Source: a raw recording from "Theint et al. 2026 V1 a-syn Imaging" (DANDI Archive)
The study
Thy1-jRGECO1a mice were injected in primary visual cortex (V1) with alpha-synuclein pre-formed fibrils, which seed aggregates, or a control solution, then imaged awake through a cranial window over the following months. The authors ask how cortical alpha-synuclein pathology affects spontaneous and visually evoked activity.

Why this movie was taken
It is one of many recordings, here 5 months after injection during drifting gratings; whether this mouse got fibrils or control is not stated. Awake, head-fixed; upper layers of V1. jRGECO1a is a red calcium indicator that brightens in neurons and their processes when they fire; aggregates are not reported. Left: fluorescence, fixed contrast. Right: same field, dF/F against each pixel's 30th percentile in this clip, 0% black to +71% white, smoothed; faint flickering grain is photon noise. 150 frames, 0 to 59.6 s, 0.4 s apart, each averaging 4 raw frames (10 Hz); an excerpt of a longer recording. 1.1 µm per pixel, each panel about 410 µm wide. Rigidly aligned; motion in depth remains; bleaching not corrected; may be rotated or mirrored. By protocol, gratings in one of 8 directions were shown to the opposite eye for 1 s, with 3 s of gray screen between; onset times and directions are not in the file.

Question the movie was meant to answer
Which neurons, if any, change their calcium signal while gratings are shown, when, and how strongly?

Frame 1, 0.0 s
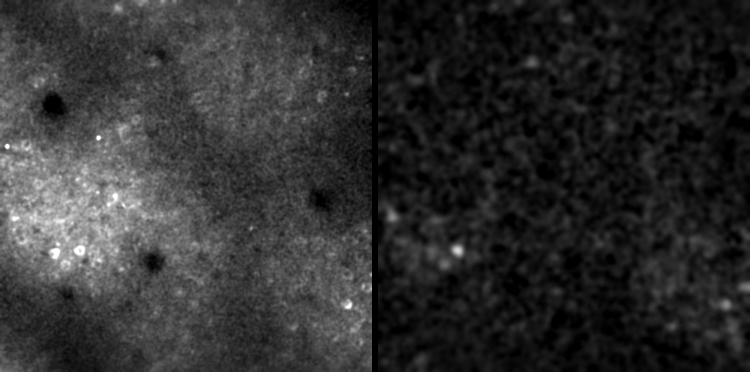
These are pyramidal neurons in the upper layers of mouse V1, expressing jRGECO1a from the Thy1 promoter. Spikes open voltage-gated calcium channels, calcium binds the indicator, and the cell brightens. In V1 of Thy1-jRGECO1a mice the signal then halves within about 0.1–0.2 s of the end of a response [PMC6181368], so at 0.4 s a frame a cell can return to baseline between one frame and the next. Somata appear as rings because the indicator is largely kept out of the nucleus. The haze between them is neuropil, the mesh of dendrites and axons, and the round dark gaps are probably blood vessels crossing the plane. Visual input normally drives sparse, direction-tuned subsets of these cells, and the recording asks whether gratings still do so in cortex that may carry alpha-synuclein aggregates.

At the start the network is mostly quiet, with most somata and neuropil near their own baseline. One soma of a bright neighbouring pair is clearly above baseline while its partner is only weakly raised, so resting brightness, which reflects expression and resting calcium, does not by itself mean firing. An isolated soma near the lower far edge and a few other cells are also weakly raised. These may be decaying transients from earlier spikes; a single frame cannot tie them to a grating.

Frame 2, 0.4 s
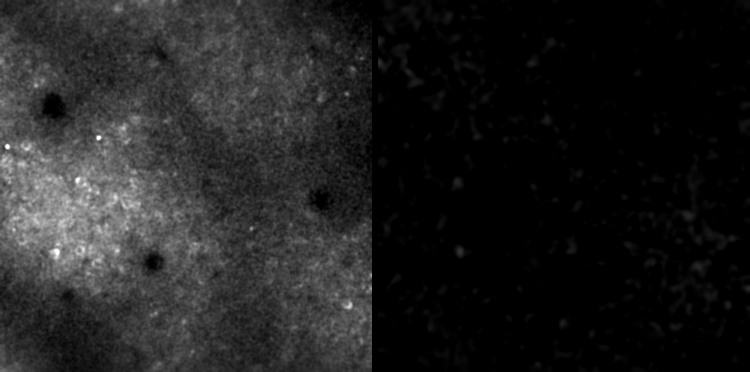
Calcium falls in neurons and neuropil together, leaving almost nothing above baseline. Average tissue brightness drops by about 9% within 0.4 s and the active member of the bright pair loses most of its signal. Thy1-jRGECO1a clears fast enough for this, so the drop can be read as shared activity ending.

A shift in depth would be the main alternative, but the anatomy does not support one: the ring-shaped somata keep their places and shapes as well as in other frames, and two compact bright spots along the patch's border, which a defocus should blur, are undimmed. A small focus change cannot be excluded. Neuropil pools the activity of very many axons and dendrites, so a field-wide change points to input shared across this piece of cortex. No neuron shows a convincing new transient, and a single drop cannot be tied to a grating.

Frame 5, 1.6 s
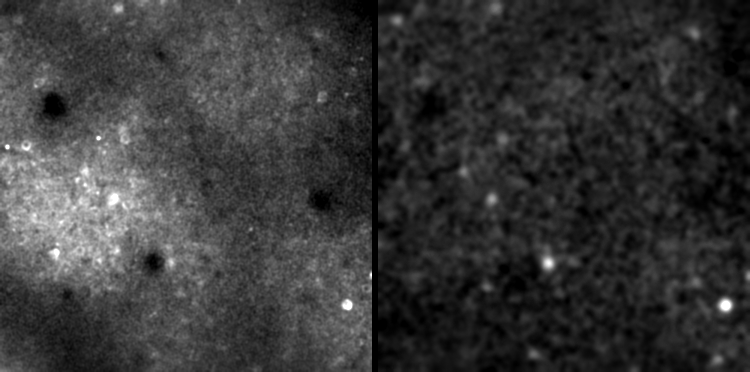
A few neurons are now firing while most of their neighbours stay near baseline, the first convincing transients in this clip. The isolated soma near the lower far edge, weakly raised at 0.0 s, is up again at 0.8 s and reaches the +71% ceiling by 1.6 s. A soma beside the lower vessel, on the side away from the bright patch, follows from 1.2 s and is almost as strong at 1.6 s, when a third, in the patch, brightens more modestly. The first cell builds up in place, as expected if repeated spikes load calcium faster than it is cleared.

Neuropil also lifts across the field at 1.6 s. Known rings show no change of section, so this is probably shared synaptic input rather than refocusing, and it is far too weak to make these cells stand out. Sparse recruitment within about 0.8 s could fit a grating or spontaneous activity; without onset times, only recurrence at the 4 s stimulus cycle would favour a visual response.

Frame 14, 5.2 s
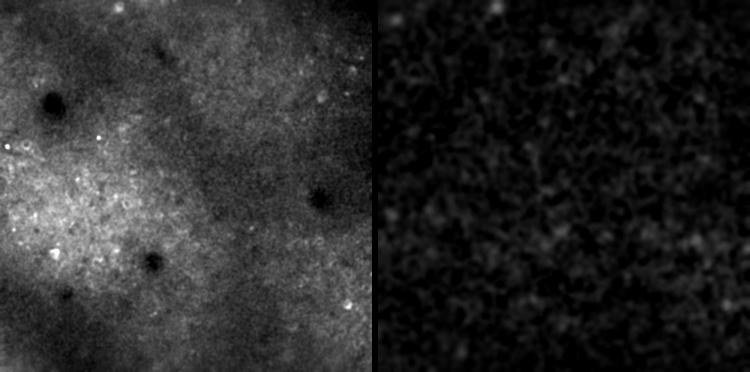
Firing passes between small groups of neurons, then the network falls quiet. The vessel-side soma is back near baseline by 2.4 s, while the isolated soma stays at the ceiling and a cell touching it has joined. A ring-shaped soma by the upper vessel peaks at 2.4 s and is near baseline 0.4 s later, which this fast indicator allows once spiking stops. The isolated cell and its neighbour fade through 2.8 and 3.2 s, a slower fall that suggests spiking tapered off.

At 3.2 s neuropil and several scattered somata lift together, with one upper soma standing out, then two other cells flash at 3.6 s and the field subsides by 4.0 s. The anatomy holds still, so shared synaptic input is a better account than focus.

By 5.2 s most cells are at baseline, apart from a modestly raised soma at the top edge. The isolated cell is weakly raised at 4.8 s, one 4 s cycle after its first rise, too little to decide whether a grating drove it.

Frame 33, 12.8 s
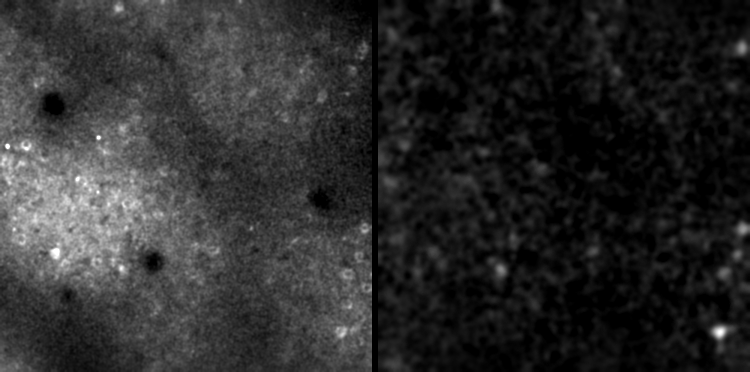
The isolated neuron near the lower far edge fires again, and spiking then moves between small, different groups. It is back at the +71% ceiling from 5.6 to 6.4 s, exactly 4.0 s after its bout at 1.6–2.4 s, then fades to baseline by 7.2 s. That matches one stimulus cycle, but it stays silent around 10 s, when the next bout would fall. A direction-tuned cell would skip gratings it does not prefer, so drive remains plausible and unproven.

The whole field is dim at 7.2–7.6 s, probably because shared input is low, since the anatomy holds. Even so, one upper far soma is at the ceiling at 7.6 s and another peaks at 8.0 s. By 10.4 s four or five cells in the upper half are active, including one isolated soma and two at the edge of the bright patch, and a near-edge soma flares at 10.8 s. Neuropil lifts at 11.2–12.4 s, about two cycles after its lift at 3.2 s. At 12.4–12.8 s a strongly raised soma lies about 30 µm from the repeatedly firing cell but is a separate neuron. The top-edge soma is raised at 5.6–6.4 s and again from 9.6 s, too irregularly to establish grating drive.

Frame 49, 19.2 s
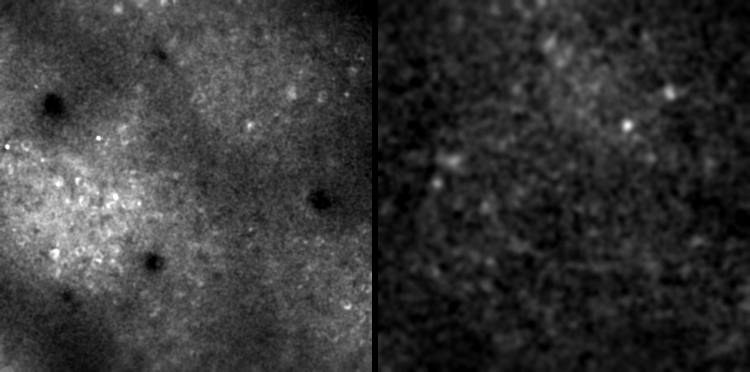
A rhythm begins to show: activity swells across the field, dies away and swells again at multiples of about 4 s. At 15.2–15.6 s neuropil is lifted and several neurons fire, including a bright-pair member, the vessel-side soma and two somata in and beside the patch. Few cells remain raised at 16.0 s. Tissue brightness then sinks to about 9% below its usual level at 17.6–18.0 s and stays low through 18.8 s. Rings and compact spots stay in place, so this is better read as a lull in shared input than as motion.

By 19.2 s neuropil surges again and two compact somata in the upper far half are strong. One was already raised at 18.4 s, while the field was still dark, which supports firing rather than refocusing. The field's lifts at 3.2, 11.2–12.4, 15.2 and 19.2 s are close to whole multiples of 4 s apart, as expected if gratings pace the network.

The strong far-edge cell from 12.8 s is near baseline by 14.0 s. The top-edge soma's raised periods, near 5–6, 10–12 and 13.6–14 s, do not fit a simple 4 s rhythm, although direction tuning could make a visual response skip cycles.

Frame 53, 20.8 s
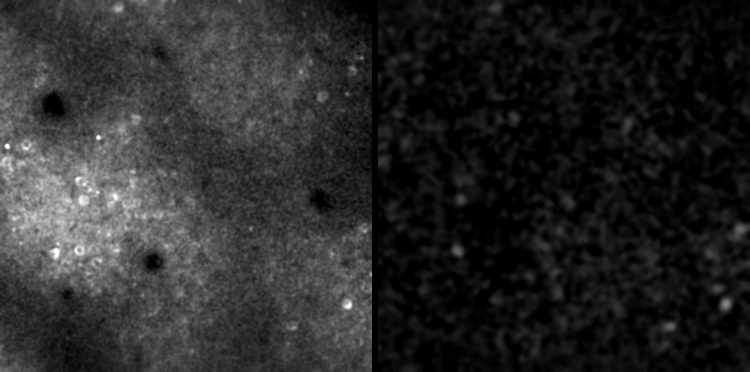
Activity hands over to another small set of neurons while the field-wide swell subsides. At 19.6 s a soma in the bright patch brightens sharply, with one beyond the patch's edge and a weaker spot in the lower far region. The patch cell has lost most of its signal by 20.0 s, whereas the edge cell fades stepwise through 20.8 s. The two compact somata from 19.2 s also decline in steps, one to about half at 19.6 s and lower at 20.0 s, which fits spiking followed by calcium clearance. A bright-pair member takes a brief turn at 20.0 s.

Neuropil stays lifted until 20.0 s and subsides by 20.4 s, a brief wave of shared input lasting about a second, which would suit a 1 s grating.

At 20.8 s the repeatedly firing soma near the lower far edge, silent since about 7 s, begins to rise as the field dims, so it is probably firing again. No onset times are available to tie these cells to a grating directly.

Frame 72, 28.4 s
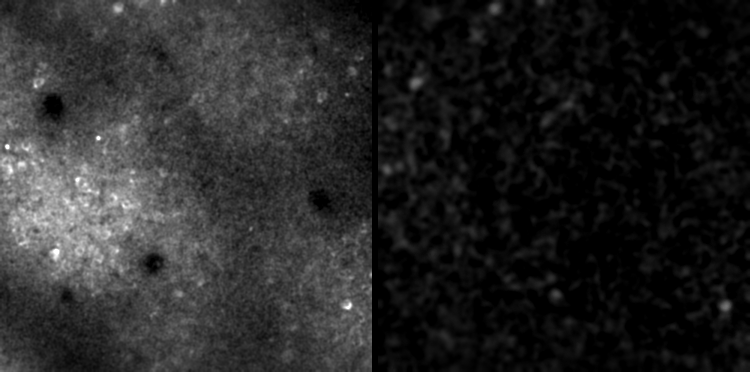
The repeatedly firing neuron near the lower far edge is active again, and two touching neurons just below it produce one of the strongest bursts so far. The upper cell is strong from 21.2 to 22.0 s and fades to near baseline by 23.2 s. As it falls, the touching pair below surges to the +71% ceiling at 22.4–22.8 s, so these close neighbours fire in sequence rather than together. The upper cell is back at the ceiling at 25.6 s, together with one of the pair, is weak by 27.2 s and slightly raised again at 28.4 s. Its bouts near 1.6–2.4 and 5.6–6.4 s were also 4.0 s apart, as are these two within a frame, but it was silent between about 7 and 20 s.

Neuropil swells at 22.8–23.2 s, about 4 s after 19.2 s, and again at 26.4–26.8 s, which extends the field-wide rhythm. Other cells take brief turns: a near-edge soma at 25.2 s, one at the top edge at 26.4 s and one in the patch at 26.8 s. The top-edge soma seen earlier again rises irregularly, at 21.6–22.4 and 24.4–24.8 s.

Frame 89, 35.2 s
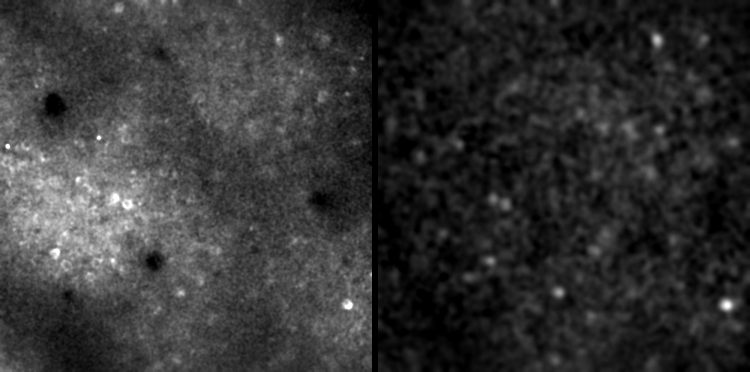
The repeatedly firing neuron near the lower far edge keeps returning, and a set of neurons spread across the field fires together. The far-edge cell reaches the ceiling at 29.2 s, vanishes for a single frame at 30.0 s as the whole field dips, is at the ceiling again at 30.4–30.8 s, and returns at 34.8–35.2 s after falling to baseline. Whether 29.2–30.8 s is one bout or two is unclear, and the spacing is too uneven to follow every 4 s cycle.

From 30.8 s a soma just above it rises and is at the ceiling at 31.2–31.6 s. At 31.6 s, as neuropil peaks, it is joined by a soma beside the larger upper vessel, one in the upper part of the field and one on the patch side of the lower vessel. Cells this far apart firing together suggest a common drive, which a preferred grating would provide.

The field is dim at 33.2–34.0 s with its anatomy in place, probably a lull in shared input. The touching lower far-edge pair then fires at 34.4 s, and neuropil peaks at 35.2 s, 3.6 s after its last swell, with two neighbouring patch cells and an upper far soma raised.

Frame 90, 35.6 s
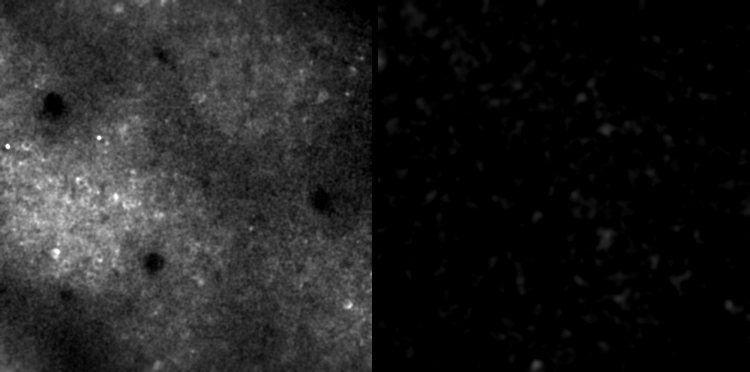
The swell of activity ends abruptly, and both neuropil and somata lose calcium. Average tissue brightness falls by about 11% within 0.4 s. The two neighbouring patch cells dim but their bodies remain in view, compact static spots are undimmed, and the pattern of rings matches other frames, so a new optical section is not needed to explain the drop. Neuropil falling with the somata suggests that shared input has been withdrawn, although a slight focus change cannot be excluded.

The neuron near the lower far edge falls from the ceiling region to barely above baseline while staying visible as a dimmer soma, and the upper far soma drops out of sight against its surroundings. Thy1-jRGECO1a clears fast enough for both to be real ends of firing. The lull follows a field-wide peak at 35.2 s, as the earlier lull at 17.6–18.8 s preceded the peak at 19.2 s, so the network is alternating between brief recruitment and quiet.

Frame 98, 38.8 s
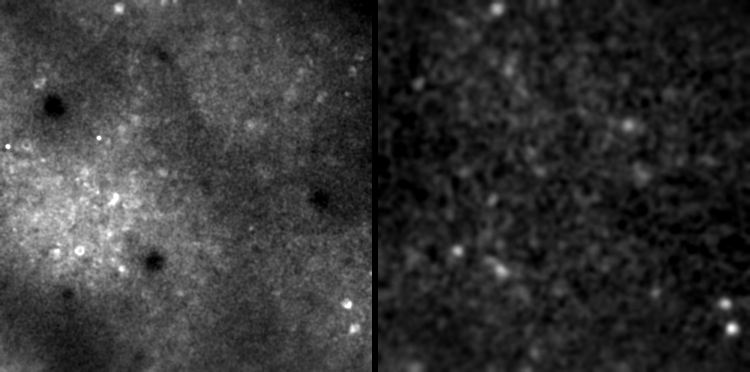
Two neighbouring neurons at the lower far edge fire together as the next swell of activity builds: the repeatedly firing cell and the soma just below it. Both are near baseline at 37.6 s, weakly raised at 38.0 s and near the +71% ceiling by 38.4 s. At 38.8 s the lower cell stays strong while the upper fades a little, as expected if its spiking has slackened. They far exceed the weak neuropil rise, so they are firing. They were offset at 22 s, so the two do not always act together.

Before this, the field stays quiet, deepest at 36.0 and 37.2–37.6 s, apart from a partial recovery at 36.4–36.8 s. By 38.8 s neuropil is rising strongly, with the top-edge soma, an upper far soma, a bright-pair member and a soma on the patch side of the lower vessel also raised, while one patch soma from 38.4 s has faded.

The far-edge cell's bouts since 21 s are 3 to 6 s apart, which follows the 4 s stimulus cycle only loosely. The field-wide swells keep closer time: this one comes just under 4 s after 35.2 s.

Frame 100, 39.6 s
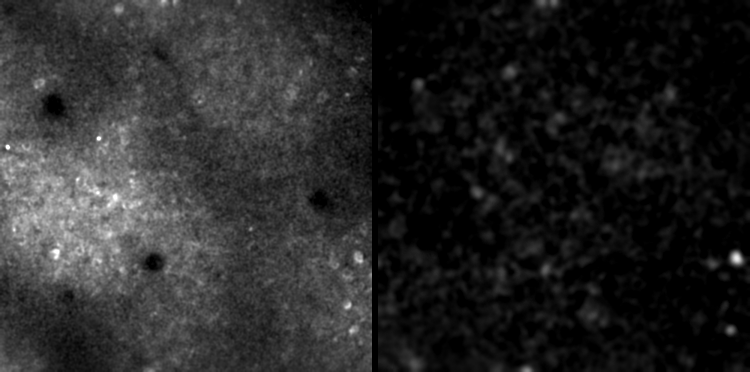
A set of distant neurons that fired together at 31.6 s fires together again as the field-wide swell peaks. At 39.2 s the soma on the patch side of the lower vessel, an upper one and one by the larger upper vessel are strong together, with neuropil lifted 4.0 s after its peak at 35.2 s. The interval from 31.6 s is 7.6 s, close to two stimulus cycles, so a shared visual drive becomes more likely.

The three drop close to baseline by 39.6 s as neuropil subsides, within what calcium clearance allows. The joint bout of the two lower far-edge neurons also ends: the upper is near baseline by 39.2 s, whereas the lower fades stepwise to moderate by 39.6 s. The soma just above them, which also fired with the set around 31.2–31.6 s, is strong at 39.2 s and stronger at 39.6 s. It outlasts the rest while the field dims, which favours continued firing.

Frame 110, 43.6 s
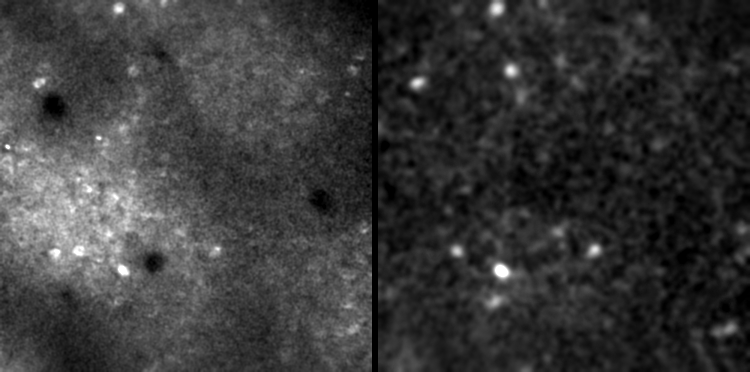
The network becomes active in more places at once than in most earlier frames, with spiking passing from the lower far edge to cells around the vessels. The field is moderately dim from 40.4 to 41.6 s, a lull between swells. By 42.0 s the lower far-edge cell is at the ceiling, joined by the soma touching it at 42.4 s; they fade through 43.2 and 43.6 s. The repeatedly firing cell above them is only weakly raised at 42.0 s, so it contributes little to this bout.

At 43.6 s, with neuropil at its peak, the set seen at 31.6 and 39.2 s fires a third time: the soma on the patch side of the lower vessel, which also rose at 42.4–42.8 s, the upper soma and the one by the larger upper vessel. The top-edge cell and a bright-pair member are raised too.

The set's events are 7.6 and then 4.4 s apart, close to two cycles and one, and the lower far-edge cell repeats after about 4 s. This joint recurrence of far-apart cells makes grating drive more plausible than any one cell's timing does, though arousal could also recruit them together. A slight plane shift may have begun by 43.6 s.

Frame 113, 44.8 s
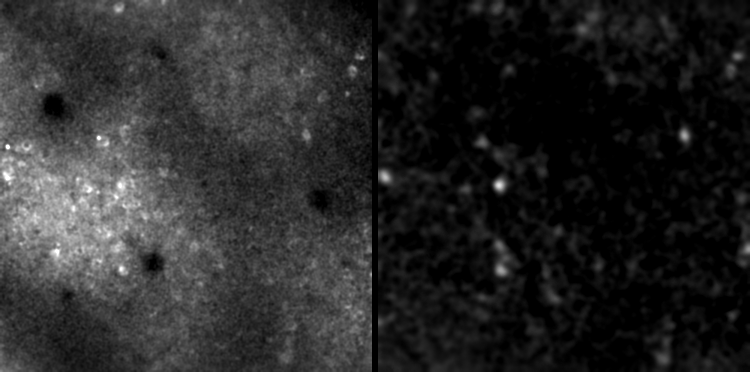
The burst around the vessels winds down, and the soma on the patch side of the lower vessel gives the clearest single-cell transient of this stretch. It holds the ceiling from 43.6 to 44.4 s and falls to moderate by 44.8 s, as expected when spiking stops and calcium is cleared. The upper soma and the top-edge cell fade over a similar time. The soma just below the lower-vessel cell is already raised at 43.6 s, peaks at 44.0 s and fades stepwise through 44.4 s, and the one by the larger upper vessel falls to weak at 44.4 s. Members of one burst therefore stop at slightly different moments. The plane is a little displaced here, which may change some heights but does not explain such different time courses.

By 44.8 s one patch soma, one at the near edge and one in the upper far half stand out, each rising as the burst fades.

The lower-vessel cell's plateau places its recurrence about 4.4 to 5.2 s after 39.2 s, a looser fit to the 4 s cycle than its first frame suggests.

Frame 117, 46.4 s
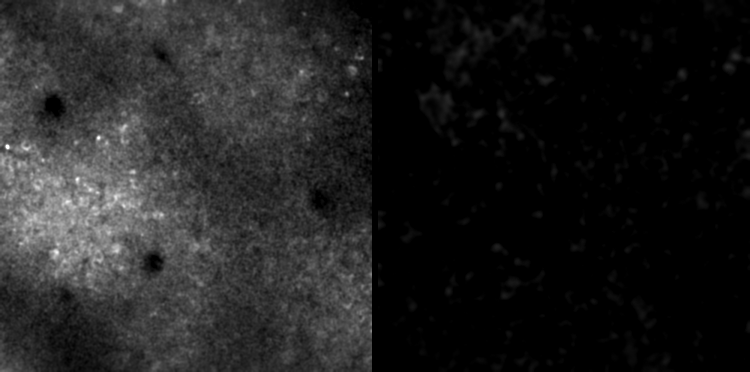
The network falls quiet again after its largest burst so far. Most of the field drops below baseline by 45.2 s, including neuropil, and stays about 7–10% low through 46.4 s. The rings and compact spots are back in their usual positions in these dim frames, so the darkness is not a loss of focus; it is probably another lull in shared input.

The three standout somata end at different speeds. The near-edge cell almost vanishes by 45.2 s, the upper far soma is only weakly raised then, and the patch soma lasts at moderate strength until 45.2 s before disappearing by 45.6 s. The lower-vessel cell fades unevenly and is gone by 46.0 s, which fits a last few spikes followed by calcium clearance.

At 46.4 s, about one cycle after their 42.0–42.8 s bout, the lower far-edge pair shows no response. Because the section is intact, this looks like a skipped cycle. A direction-tuned pair would skip gratings it does not prefer, so the silence neither proves nor excludes grating drive.

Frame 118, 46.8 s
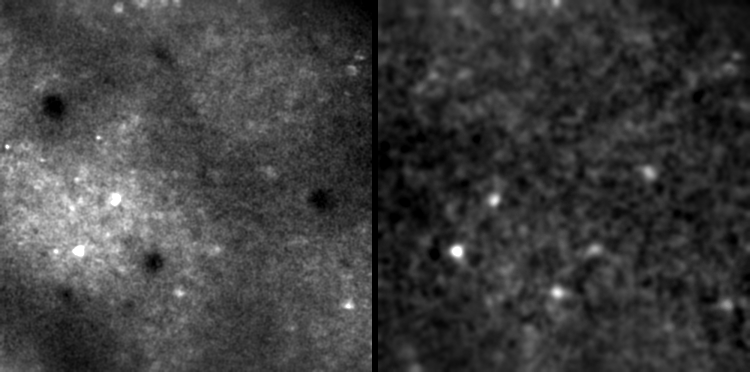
The next swell arrives abruptly: average tissue brightness jumps by about 16% within 0.4 s, the largest rise in the clip so far, and a sparse set of neurons stands well above it. The previous troughs and peaks place a swell here, so a wave of shared input, probably grating-evoked, is the likelier main cause. However, the plane also shifts: the compact static spots shrink and ring detail changes, so part of the somatic signal may come from a different section.

Two patch somata are strong, one of them the bright-pair member at the +71% ceiling, together with a soma just below the lower vessel. Another on the patch-distant side of that vessel and one in the upper far half are weaker. The pair's other member stays near or below baseline, so the brightening is cell-specific. Thy1-jRGECO1a can rise this fast, although the active somata look filled rather than ring-shaped, as a changed section would also produce.

The repeatedly firing soma near the lower far edge is moderately raised, while the pair below it stays quiet.

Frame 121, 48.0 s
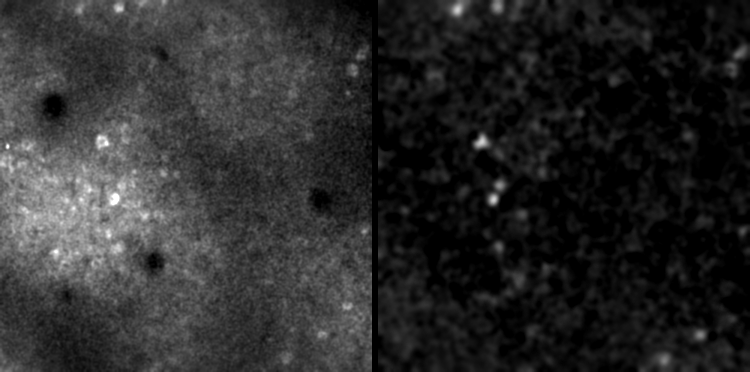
One patch neuron now gives a convincing transient. The upper of the two raised at 46.8 s is at the +71% ceiling at 47.2 s, still strong at 47.6 s and moderate by 48.0 s, the gradual decay expected as spiking stops and calcium is cleared. The earlier ceiling cell also fades in steps, to moderate at 47.2 s and weak at 47.6 s, so firing probably contributed although its filled body gave way to a ring as the section changed.

The lower far-edge soma reaches the ceiling at 47.2 s and is back at baseline by 48.0 s. Its position identifies it as the repeatedly firing neuron, not a member of the touching pair active at 42.4 s, so the pair skips this cycle while its neighbour fires.

By 48.0 s the tissue has clearly shifted: the compact static spots weaken and ring patterns change. A ring-shaped soma at the patch's upper edge strengthens, with two at the top edge. They are therefore partly entering the plane, though added firing is possible.

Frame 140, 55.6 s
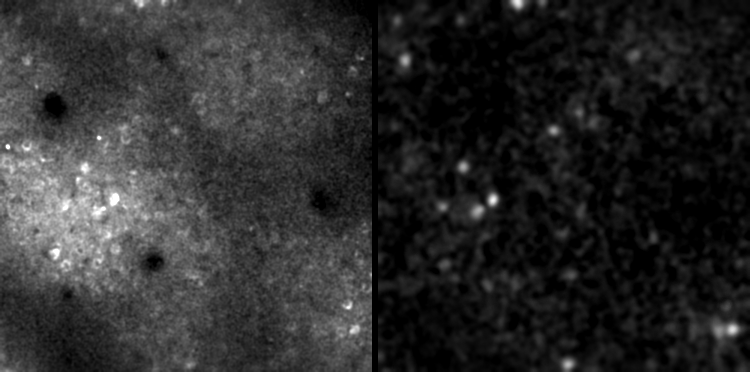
Sparse firing resumes after a deep lull. The plane is most displaced at 48.4 s, then the usual rings return by 50.0 s, yet the field is at its darkest at 50.0–50.4 s, up to 16% below normal. Loss of focus therefore does not explain the darkness; shared input has probably fallen away. Even so, the repeatedly firing far-edge neuron is raised at 49.6 s, again at 51.6 s and most strongly at 53.2–53.6 s.

Neuropil recovers sharply at 51.2–51.6 s and swells again at 54.4–54.8 s, keeping the rhythm of about 4 s. The larger, brighter patch soma is raised at 51.2 s, weak at 52.4 s, moderate from 53.6 s, lower at 55.2 s and near the ceiling at 55.6 s, so it fires in repeated episodes rather than building up steadily. During the swell others take turns: a soma at the patch's far edge at 54.4 s, one in the lower patch at 54.8 s and one in its upper part at 55.2 s, both reaching the ceiling.

A lower soma away from the edge is strong at 53.2 s. The touching far-edge pair is raised at 55.6 s, about 13 s after its 42.0–42.8 s bout, only loosely three cycles.

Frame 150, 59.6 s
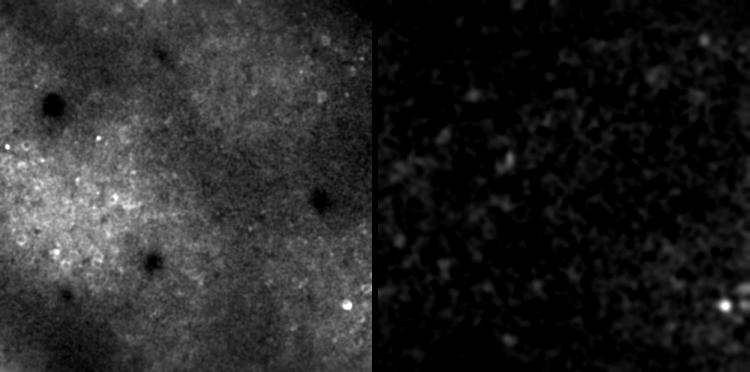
Spiking stays sparse and changes hands, ending with one strongly active neuron near the lower far edge. That soma, just above the 55.6 s touching pair, is the repeatedly firing cell. It nears the +71% ceiling at 56.8 s, is close to baseline by 57.6 s, then stays moderate to strong from 58.0 s and reaches the ceiling at 59.6 s. It outshines its surroundings even as the field dims, so firing is sustained beyond the end of the swell. Together with its uneven earlier spacing, this argues against a simple one-bout-per-grating response.

A ring-shaped patch-edge soma surges from near baseline to the ceiling at 56.8 s and fades stepwise by 57.6 s; its ring is visible before and after, so it fired briefly. At 58.0 s neuropil lifts again, with several near-edge somata; one peaks at 58.4 s and loses most of its signal by 58.8 s, within the indicator's clearance time. The patch somata from 55.6 s fade by 56.4 s.

Across the clip, neuropil and active somata swell together about every 4.0 s, the stimulus period, so the population is very probably responding to the gratings even though no single neuron's drive can be proven without onset times.

